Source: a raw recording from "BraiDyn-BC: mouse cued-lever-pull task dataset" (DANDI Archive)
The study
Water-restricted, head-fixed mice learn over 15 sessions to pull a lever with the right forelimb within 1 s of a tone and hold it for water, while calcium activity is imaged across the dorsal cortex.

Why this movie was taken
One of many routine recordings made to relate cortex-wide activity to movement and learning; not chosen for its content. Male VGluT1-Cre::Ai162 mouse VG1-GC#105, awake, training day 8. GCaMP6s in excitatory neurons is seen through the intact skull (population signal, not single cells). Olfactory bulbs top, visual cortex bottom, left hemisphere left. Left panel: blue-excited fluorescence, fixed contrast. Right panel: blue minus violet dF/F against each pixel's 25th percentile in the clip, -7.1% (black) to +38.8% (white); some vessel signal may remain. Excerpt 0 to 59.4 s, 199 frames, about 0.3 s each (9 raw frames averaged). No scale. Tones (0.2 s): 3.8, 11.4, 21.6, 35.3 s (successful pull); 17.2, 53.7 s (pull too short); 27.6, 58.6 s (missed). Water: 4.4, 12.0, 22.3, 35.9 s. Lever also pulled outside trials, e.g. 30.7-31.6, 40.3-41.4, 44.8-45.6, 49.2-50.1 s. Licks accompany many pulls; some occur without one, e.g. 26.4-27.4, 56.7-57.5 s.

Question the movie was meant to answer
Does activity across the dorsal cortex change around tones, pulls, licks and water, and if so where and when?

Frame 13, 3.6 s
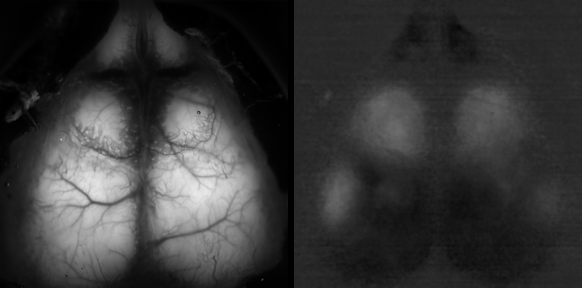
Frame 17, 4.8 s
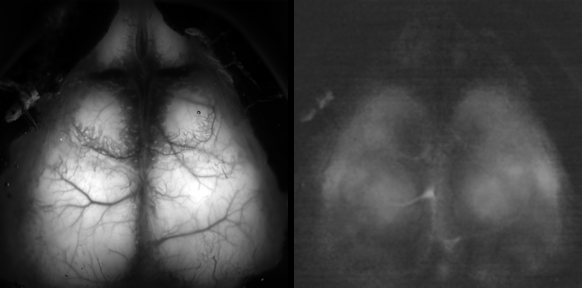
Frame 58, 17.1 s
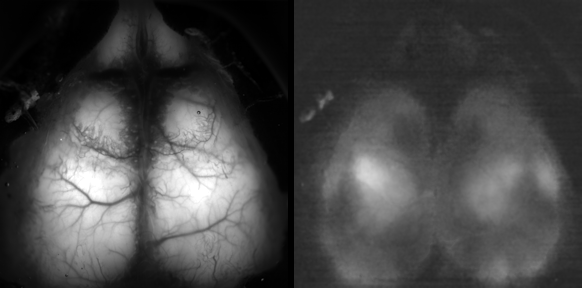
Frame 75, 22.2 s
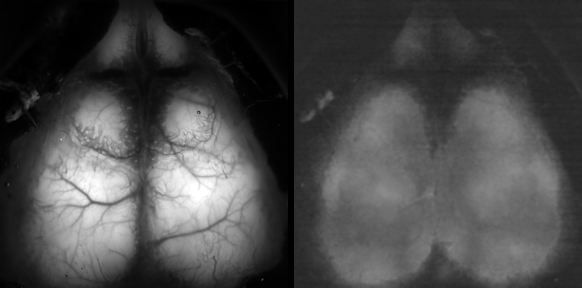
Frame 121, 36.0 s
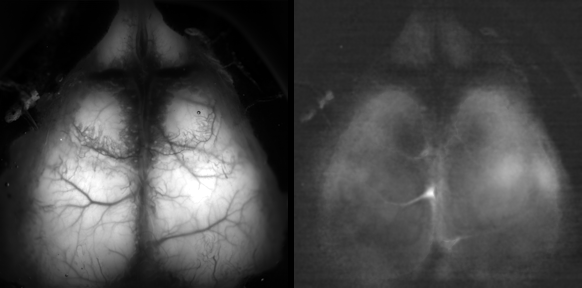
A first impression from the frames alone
Somatosensory state at tone onset separates successful from unsuccessful trials (4 versus 4). Seen: before all four rewarded tones (3.8, 11.4, 21.6, 35.3 s) somatosensory cortex is quiet, with dark bands in the kymograph and dark ovals at 3.6 and 35.4 s. Before all four unsuccessful tones (17.2, 53.7 short pulls; 27.6, 58.6 missed) it is active or still falling from an active episode (17.1, 27.0, 52.5-54.3, 57.6 s). The earlier notes applied this only to the two misses. Frontal state does not separate outcomes as well: at 11.4 s frontal cortex was below reference, yet the trial succeeded. Inference: a still animal with a quiet body-sensory network may be readier to turn sound into a held pull. Equally, ongoing movement may occupy the limb or mask the tone. The split was found post hoc in eight trials.

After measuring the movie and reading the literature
Mouse succeeded when body-sensing cortex was quiet beforehand
In one minute from one mouse, all four tones that came while its body-sensing cortex was quiet led to rewarded pulls and all four that came while it was active did not; movement before the tone may explain this here, but not clearly in a second mouse.

The test this claim most needs, whether cortex predicts success once fine-scale movement before the tone is known, cannot be run here. With the coarse movement data available, two mice disagree.

A thirsty, head-fixed mouse hears a tone and must pull a lever within one second and hold it. In this minute eight tones sounded and four were rewarded. The limb and trunk part of somatosensory cortex was quiet before 4 of 4 rewarded tones (-4 to +4%) and active before 4 of 4 others (+12 to +24%). The split survives changes of window and hemisphere and is present in blue fluorescence alone. It was noticed after the fact in 8 of 163 trials, and the best attainable p is 0.029.

It is not peculiar to body-sensing cortex: visual cortex separates the trials too, as do 59% of signal-bearing pixels; frontal cortex does not. The somatosensory signal follows the body, correlating with the load sensor at 0.79 to 0.89 in four task clips. In this clip, load was lower around every rewarded tone than around every failed one, although those 2 s bins run past the tone, and three of four failed tones came shortly after licking without a pull. Removing load, licks and lever leaves little (AUC 0.62, p 0.31). Quiet cortex also precedes all five uncued pulls in this clip. So here the simplest reading is a still mouse, ready to start a pull. That is inference.

Against it: the load bin before the tone does not separate outcomes in this mouse, and in a second mouse (three hits, six failures) load does not separate them at all (AUC 0.42), yet somatosensory level does, before and after the same correction (AUC 0.89, two-sided p 0.083). The correction is biased there, since hit bins contain the pull. That second result is itself fragile: one miss was quiet, and a longer window abolishes it (AUC 0.39). A third clip's only miss contradicts the pattern; a fourth has no failures and one hit from an active state. Without the discovery clip, hits and failures differ weakly (AUC 0.73, p 0.15), though quieter cortex goes with faster responses (rho 0.56, p 0.02, 16 tones pooled).

The data paper, in the passages read, shows pull-aligned activity and no pre-tone split by outcome. A 2026 preprint reports that the phase of a spontaneous rotational mode at cue arrival predicts lever pulling (abstract only). A 2020 study found that pre-stimulus state, most strongly in somatomotor cortex, predicts responding and reaction time even with enforced stillness. What is seen is real in this clip; its generality and cause are untested, and the idea is in print.

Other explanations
1. Cortical readiness or arousal state adding something beyond movement: about 0.25. For: other2 residual AUC 0.89; SS level correlates with response latency over 24 tones in 4 clips (rho 0.57, p 0.003; 16 tones without main 0.56, p 0.02; misses coded as late, clips pooled); engagement literature (PMC7758730). Against: residual in main falls to AUC 0.62.
2. Chance or post-hoc selection: about 0.2. For: 4 vs 4; excluding main AUC 0.73, stratified one-sided p 0.15; in other2 a mean difference this large arises in 30% of circular shifts (AUC in 4.4%); window-sensitive there. Against: 1.1% of shifts in main.
3. Task timing alone (tone 3-4 s after the last pull): contributes to the rhythm but does not separate: pull-to-tone gaps are 3.2-3.7 s for hits, 3.4-4.5 s for non-hits.
4. Blood flow, image shift or display artefact: <0.03. Blue-only keeps the split. Frame-to-frame shift is larger before non-hits in main (AUC 0.97) but only 0.02-0.04 px and reversed in other2 (0.17); it may itself reflect movement.
5. A pull already in preparation when the tone came: not excluded, and compatible with 1. Hits in main have 0.2 s latencies (annotations); quiet SS precedes uncued pulls.

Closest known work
PMC13738511 (bioRxiv 2026; opened, abstract only available; same work as PMC13746218, opened): in mouse cortex-wide calcium imaging, the phase of a spontaneous rotational mode when a randomly timed cue arrives predicts whether the animal pulls the lever. Same: ongoing cortical state at the cue predicts a cued pull. Differs: rotation phase, not SS level; pull versus no pull; the abstract does not name the dataset.
PMC7758730 (opened passages): less pre-stimulus 3-6 Hz power, largest effects in somatomotor cortex, before choices than misses and before faster reactions; small decrease in mean fluorescence before choices. Differs: visual tasks, enforced quiescence, mainly power.
PMC11016285 (abstract seen, a check, not opened): uninstructed movements and arousal predict performance states.
PMC5309852 (abstract seen, a check, not opened): self-initiation lowers spontaneous auditory-cortex firing and improves detection.
A Zagha-lab paper on a low-amplitude state was recalled but not retrieved; lead only.
Left as new: only that a mean SS level, in a lever-pull clip, splits 4 hits from 4 failures including short pulls.

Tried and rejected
Frontal state as predictor in main (AUC 0.5); in other2 it does about as well as SS (0.83). SS-specificity: rejected. Earlier pre-tone state: gone or reversed by 1.8-2.4 s in main; in other2 reversed already 0.6 s earlier (AUC 0.17). Blood flow: rejected. Time since last pull: rejected as separator. Movement as a general explanation: fits main, not shown in other2. Slope/phase: suggestive only. Not run: fine-scale movement covariates and all-trial prediction (data not supplied). Anaesthetised movie not opened: no behaviour.

